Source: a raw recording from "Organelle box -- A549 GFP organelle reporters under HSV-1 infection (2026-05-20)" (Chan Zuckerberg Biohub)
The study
Live A549 human lung adenocarcinoma cells, each well carrying one GFP organelle marker, were left uninfected or infected with mCherry-tagged herpes simplex virus 1 (HSV-1) at MOI 3 and imaged on a spinning-disk confocal every 3 h.

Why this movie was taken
It is one of 9 uninfected control fields (well D2) for the MAP4 marker, to compare with 16 infected fields (well C2). It was not chosen for what it shows and may be uneventful. Four panels show one field: top left, GFP-tagged MAP4 (microtubule marker), a maximum projection that may not span the cells' whole depth; top right, label-free phase, one plane; bottom left, the virus's mCherry channel, one plane (no virus was added here, so it is a control); bottom right, Hoechst (DNA), one plane. Eight frames, at 0, 3, 6, 9, 12, 15, 18 and 21 h after virus was added to the infected wells; 0.349 µm per pixel. Cells can move, divide or detach unseen between frames. Fluorescence is shown with gamma 0.7 and fixed contrast; the brightest parts can saturate. Bleaching, drift and focus are not corrected. Fields of one well may overlap and are not independent replicates.

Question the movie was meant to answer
Without virus, what do the cells, their MAP4 signal and their nuclei do over 21 h, as a baseline for the infected wells?

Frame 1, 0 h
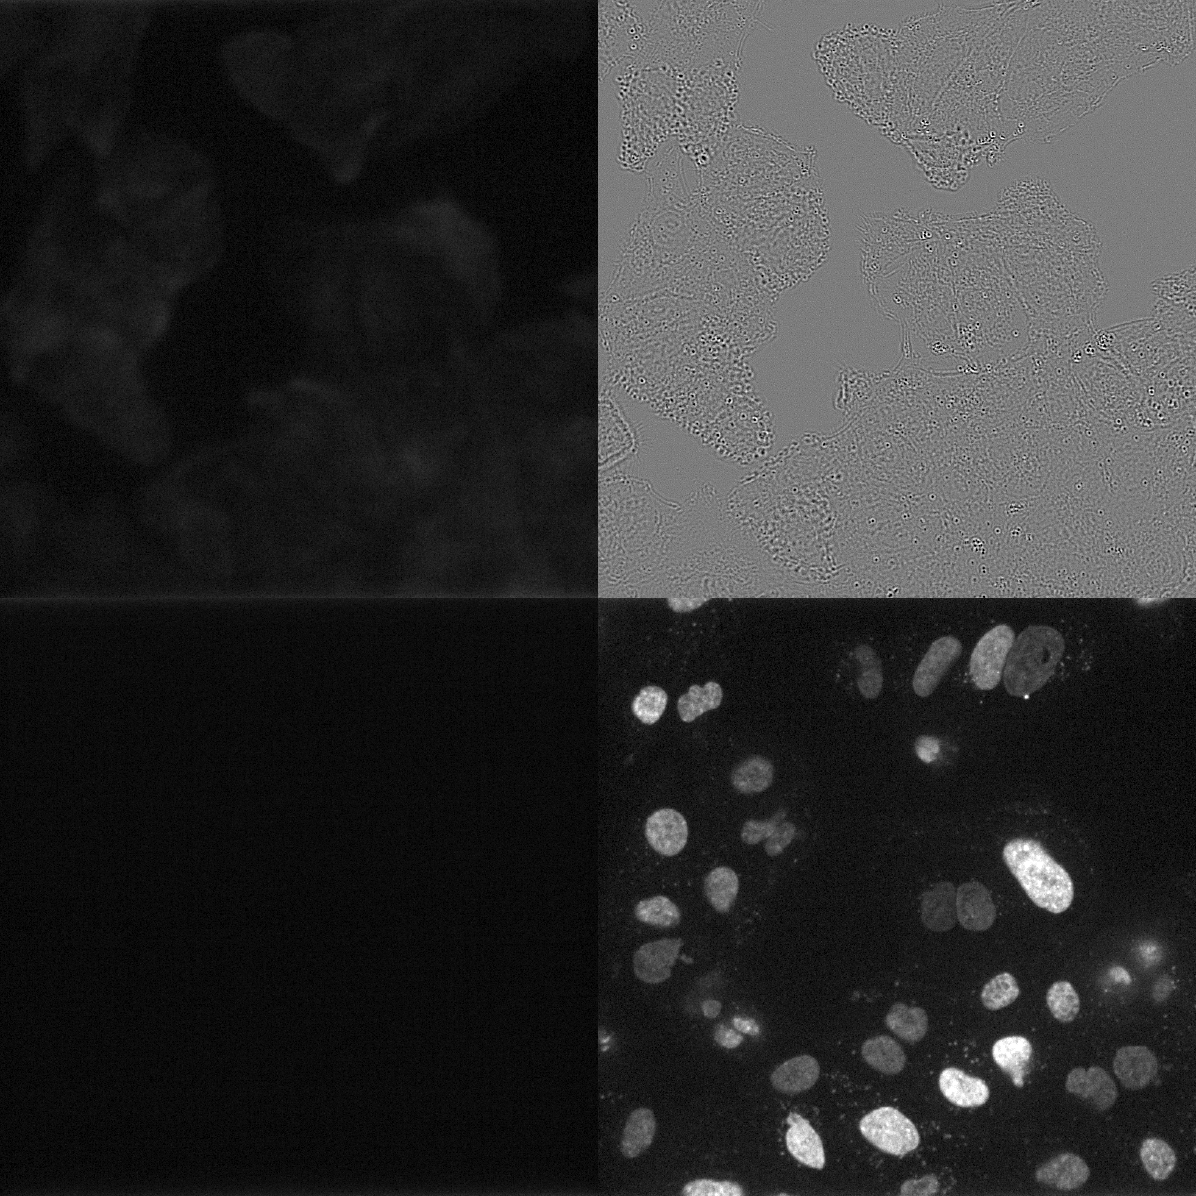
These are A549 lung adenocarcinoma cells, epithelial cells that spread flat, crawl, divide and hold together in sheets. MAP4 binds along microtubules and stabilises them; these tracks position organelles, carry cargo and are rebuilt into a spindle at mitosis. Incoming HSV-1 capsids are known to ride microtubules to the nucleus, and infection can later rearrange both the microtubules and the chromatin. This well shows what the cells do without virus.

At the start the cells form spread, adherent islands separated by bare substrate, about a fifth of the field, so they have room to migrate and grow. Many are rich in refractile granules, probably vesicles or lipid droplets, especially toward island edges. MAP4-GFP is faint and cloudy throughout the cytoplasm, with no resolvable filaments. Nuclei and granules are soft too, so poor focus is the likeliest reason, and expression cannot be judged. The mCherry channel is dark, as expected.

The nuclei are strikingly uneven in size and Hoechst brightness, which may reflect differing DNA content, compaction, dye uptake or focal height. Several are lobed or in pieces, and some sit in close pairs, suggesting binucleate cells or recent daughters. Past faulty divisions could explain these forms, though some small bright bodies may be dying cells. One cell cut by the left edge is refractile and retracted, and holds two short parallel bars of bright chromatin, probably anaphase or telophase. Division and abnormal nuclei therefore exist here without any virus.

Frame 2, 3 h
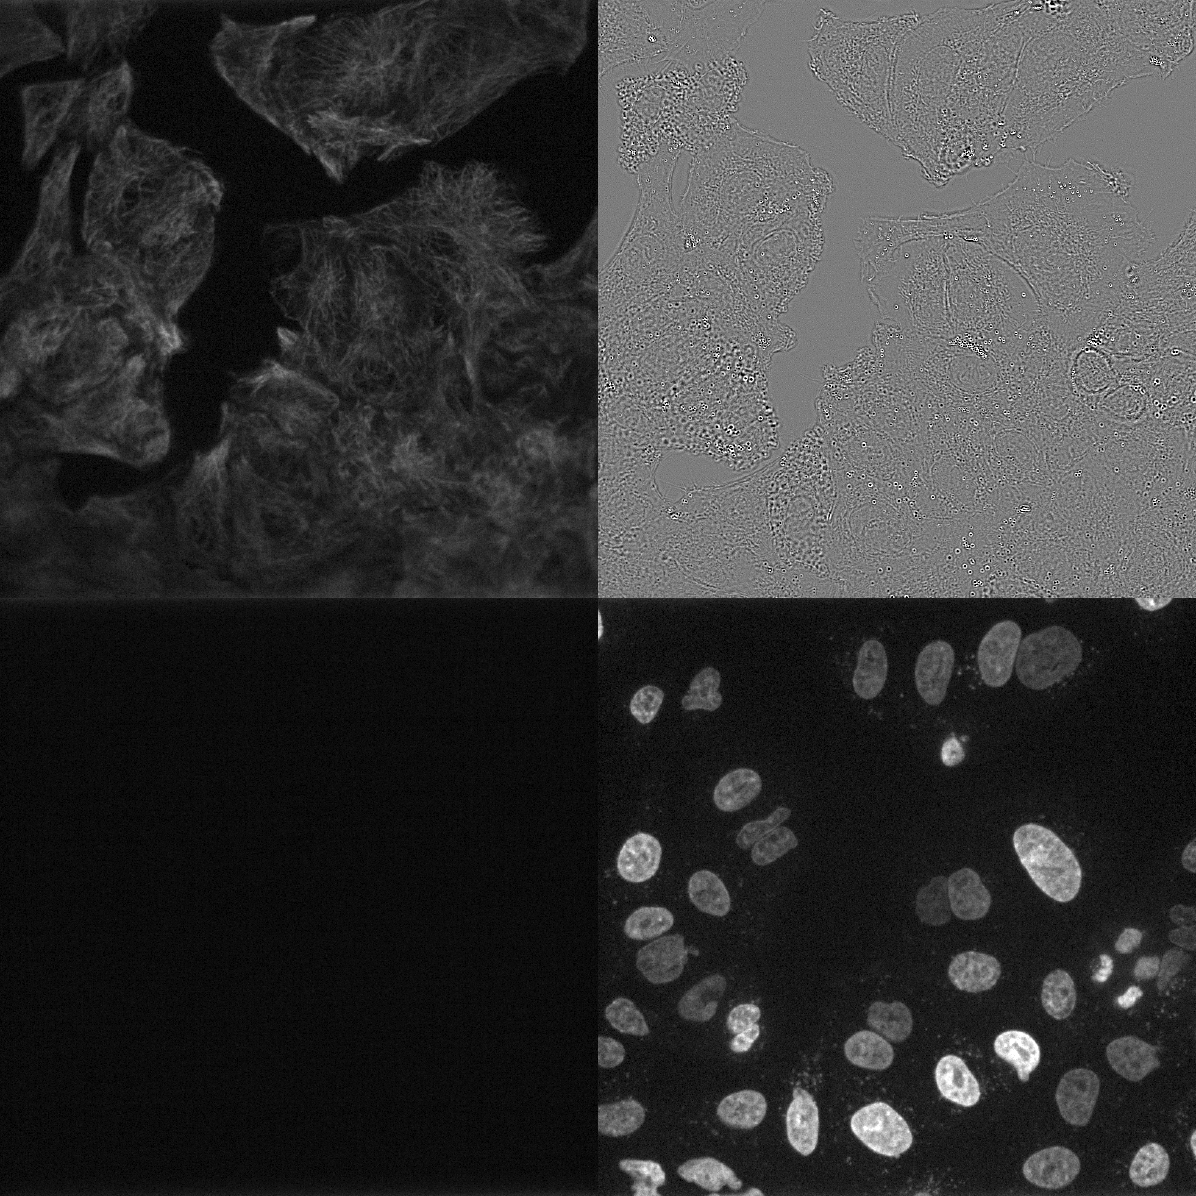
The cells keep spreading into bare substrate, and their microtubule layout can now be read. A cell on the upper side of the central island has pushed out a broad fan, with MAP4-lined tracks splaying toward its edge. Actin probably drives the advance while microtubules extend behind it, supplying membrane and adhesion regulators. Other cells narrow the gap between the left and lower islands.

Nuclear texture and granules sharpened together with the filaments, so the brighter MAP4 mostly reflects better focus and cannot be taken as new protein or microtubule assembly.

At the left edge, the retracted cell with paired chromatin bars has given way to two flattened interphase nuclei, probably its daughters after completing division. On the right, two adjacent rounded cells hold small, bright, compact chromatin masses, suggesting daughters late in division, although no anaphase was caught there and paired dying cells remain possible. Elsewhere, several lobed, tailed and paired nuclei persist, so these shapes can last for hours in cells that stay attached. The mCherry channel remains dark.

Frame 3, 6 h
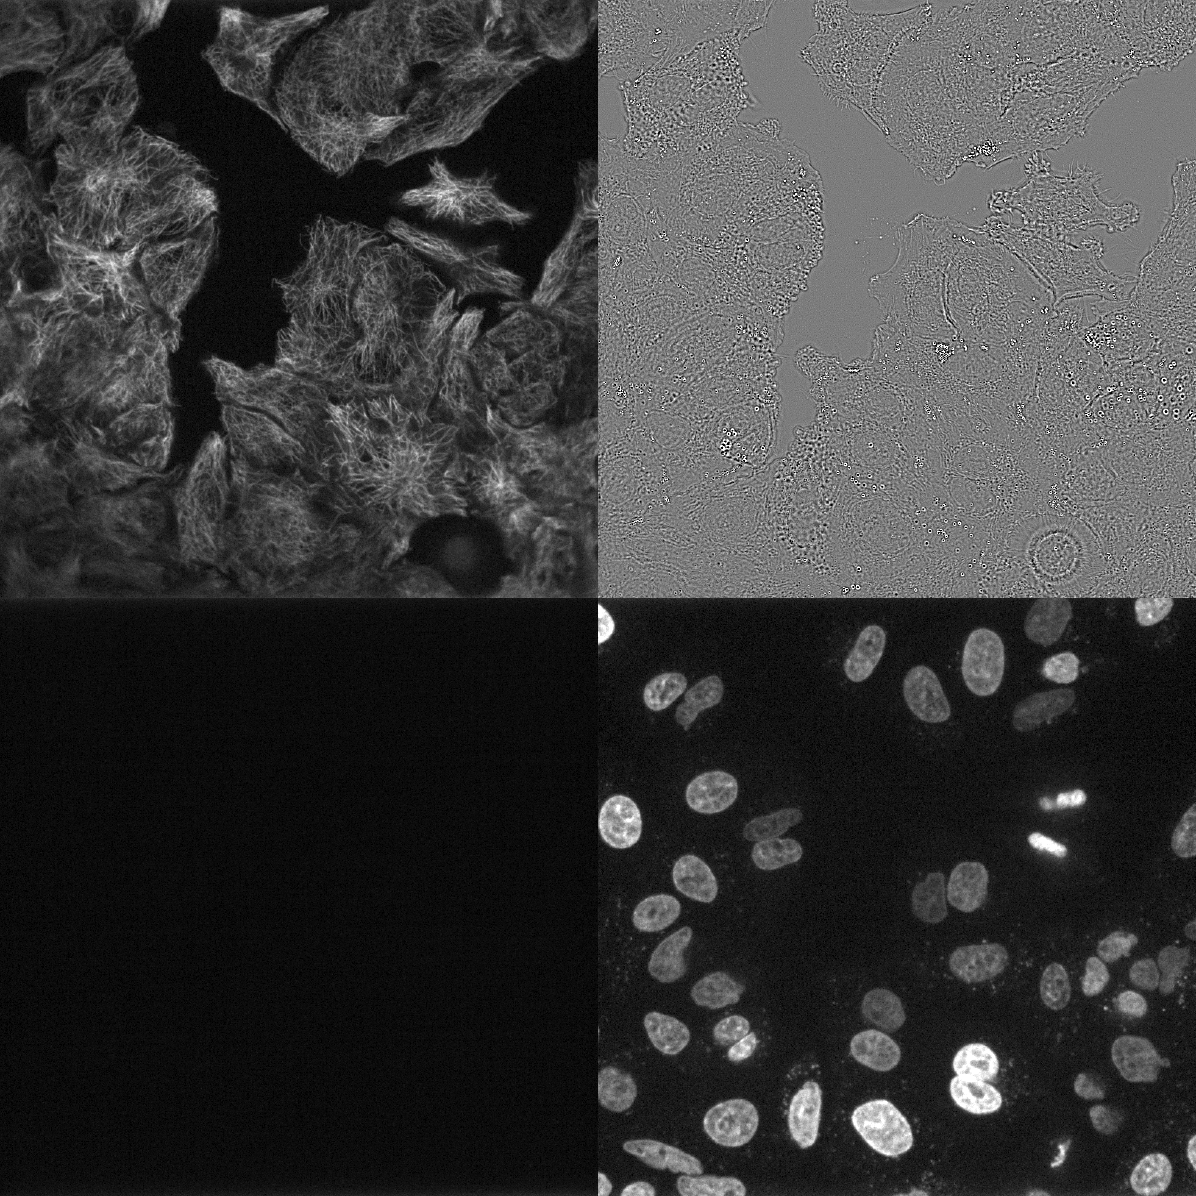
Several cells pass through division in this interval, so this uninfected baseline is a cycling population. The fan-shaped cell's large nucleus is gone, and two separate cells now sit in its place, each with a short, dense bar of chromatin. This is probably telophase or just after: the daughters are already re-adhering and refilling with MAP4-lined microtubules while their chromosomes remain compact. One bar has a beaded end, perhaps from uneven segregation.

The compact pair on the right now has larger, dimmer nuclei in flattened cells. That favours division over death, as daughters decondense chromatin and respread within hours. Near the lower right, a cell has rounded up over dense, irregular chromatin, probably in mitosis, although early death is possible. Its MAP4 is a dark, blurred disc, likely because the tall cell lies largely outside the imaged depth.

At the tip of the upper island, the small, compact nucleus of a granular cell is gone and only a cluster of refractile granules remains. The cell may have died, or moved inward, where a small bright nucleus has appeared; the interval hides which.

The touching bright nuclei look like two earlier neighbours brought together, not new daughters. Microtubules are sharper field-wide, so better focus may contribute. mCherry stays dark.

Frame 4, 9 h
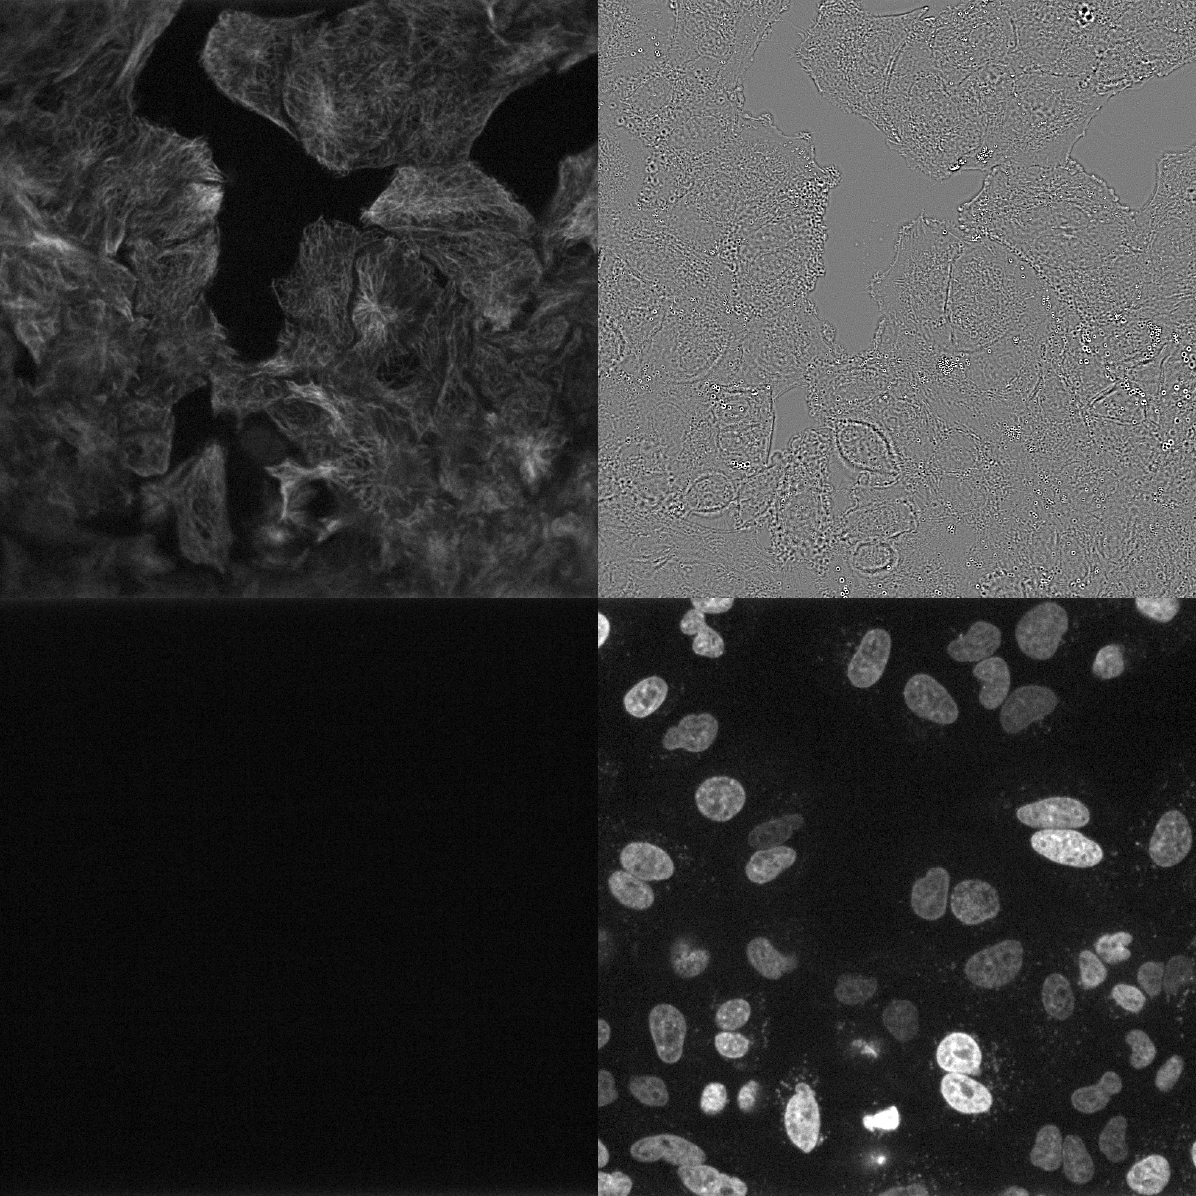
Divisions caught at 6 h now appear to be ending in interphase. Where the two dense chromatin bars lay, two large, textured nuclei sit flank to flank, so the daughters probably re-formed their nuclear envelopes and decondensed their chromatin within 3 h. Their cytoplasm has spread into a broad, MAP4-lined sheet that now touches the upper island. A thin MAP4-edged seam and a short refractile bar lie between the nuclei, so these are most likely two cells in tight contact; the bar may be a midbody remnant or a short stretch of cell border.

The rounded cell at lower right has been replaced by two flattened neighbours with dim nuclei, favouring mitosis over death. In the upper island, two smaller nuclei occupy the place of one large one, probably an unseen division.

More cells are now dividing in the lower centre: a large bright nucleus has given way to a very dense chromatin block, likely mitotic. Blurred bright chromatin nearby could be another mitosis or dying material. Further left, two small, bright nuclei, one inside a refractile rounded cell, stand where one large nucleus lay, probably fresh daughters.

Spreading and proliferation narrow the bare channel between islands. mCherry stays dark, so this turnover needs no virus.

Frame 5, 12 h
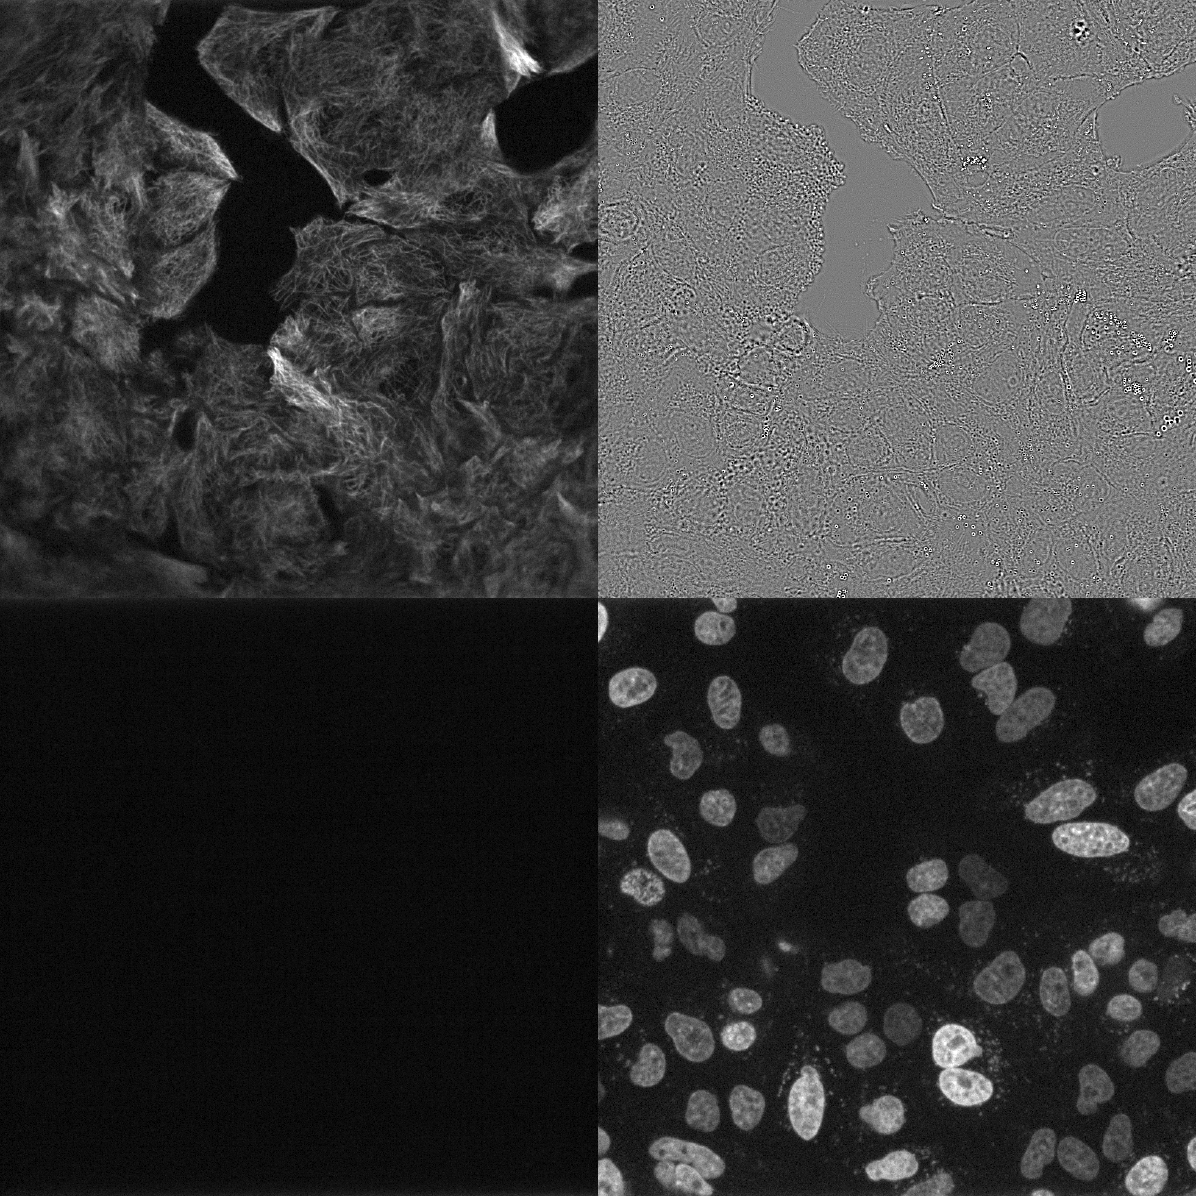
Several mitoses now resolve into interphase pairs. In the lower centre, two rounded nuclei have replaced the dense chromatin block and the blurred body below it, and another pair sits where the second blurred chromatin was. This favours division over the dying material I had considered. The rounded cells there have flattened, and microtubules have filled their places.

In the central island, two adjacent nuclei have become four smaller ones, so both cells probably divided unseen. Such near-synchrony could mean they were sisters, though chance is possible. At the lower left edge of the bare channel, two rounded cells hold faint, small chromatin bodies where a lobed nucleus lay. They are probably telophase daughters lying partly out of focus.

The fan cell's large daughter nuclei have moved slightly apart, and a distinct MAP4-poor groove now runs between them, confirming two daughter cells, not one binucleate cell. Their sheet and the upper island now nearly join, leaving a seam and a small hole as crowding closes the substrate. mCherry remains dark.

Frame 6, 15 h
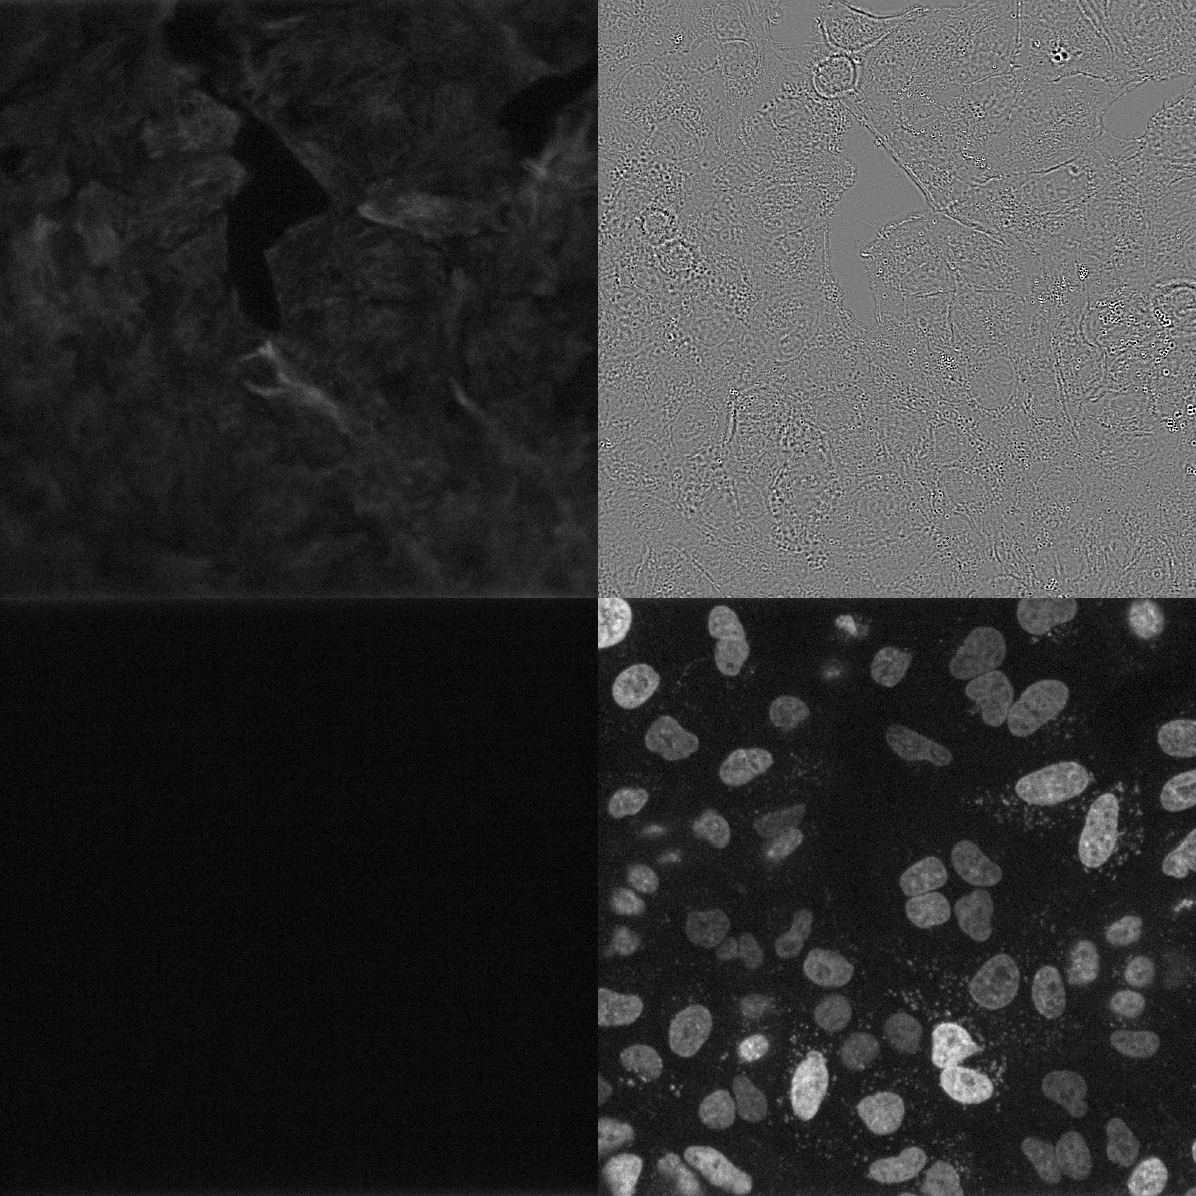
The cells keep dividing and closing the bare channel, and the abrupt MAP4 dimming, by about two thirds above background, is more likely lost focus than microtubule loss. Filaments blur across the whole field while the cells stay flat, and phase detail and many nuclei soften slightly in the same frame, whereas microtubule collapse in nearly every cell at once would be surprising. In another uninfected field of this well, MAP4 faded to a haze at 3 h and was filamentous again at 12 h. Bleaching could add dimming but not blur. MAP4 therefore says little about microtubules here.

At far left, the coarsely speckled nucleus of 12 h, probably in prophase, has given way to two small nuclei. Beside it, a large oval nucleus is replaced by two rounded cells with faint, small chromatin bodies, probably late in division. Two more cells with small chromatin masses near the channel's upper end may also be daughters, but their parent is unclear. At the right edge, a refractile rounded cell holds a narrow bar of condensed chromatin, probably a metaphase plate seen side-on.

The islands now meet at the channel's upper end, enclosing a shrinking pocket. The fan cell's daughter nuclei have separated further and one has turned, as independent cells would. mCherry stays dark.

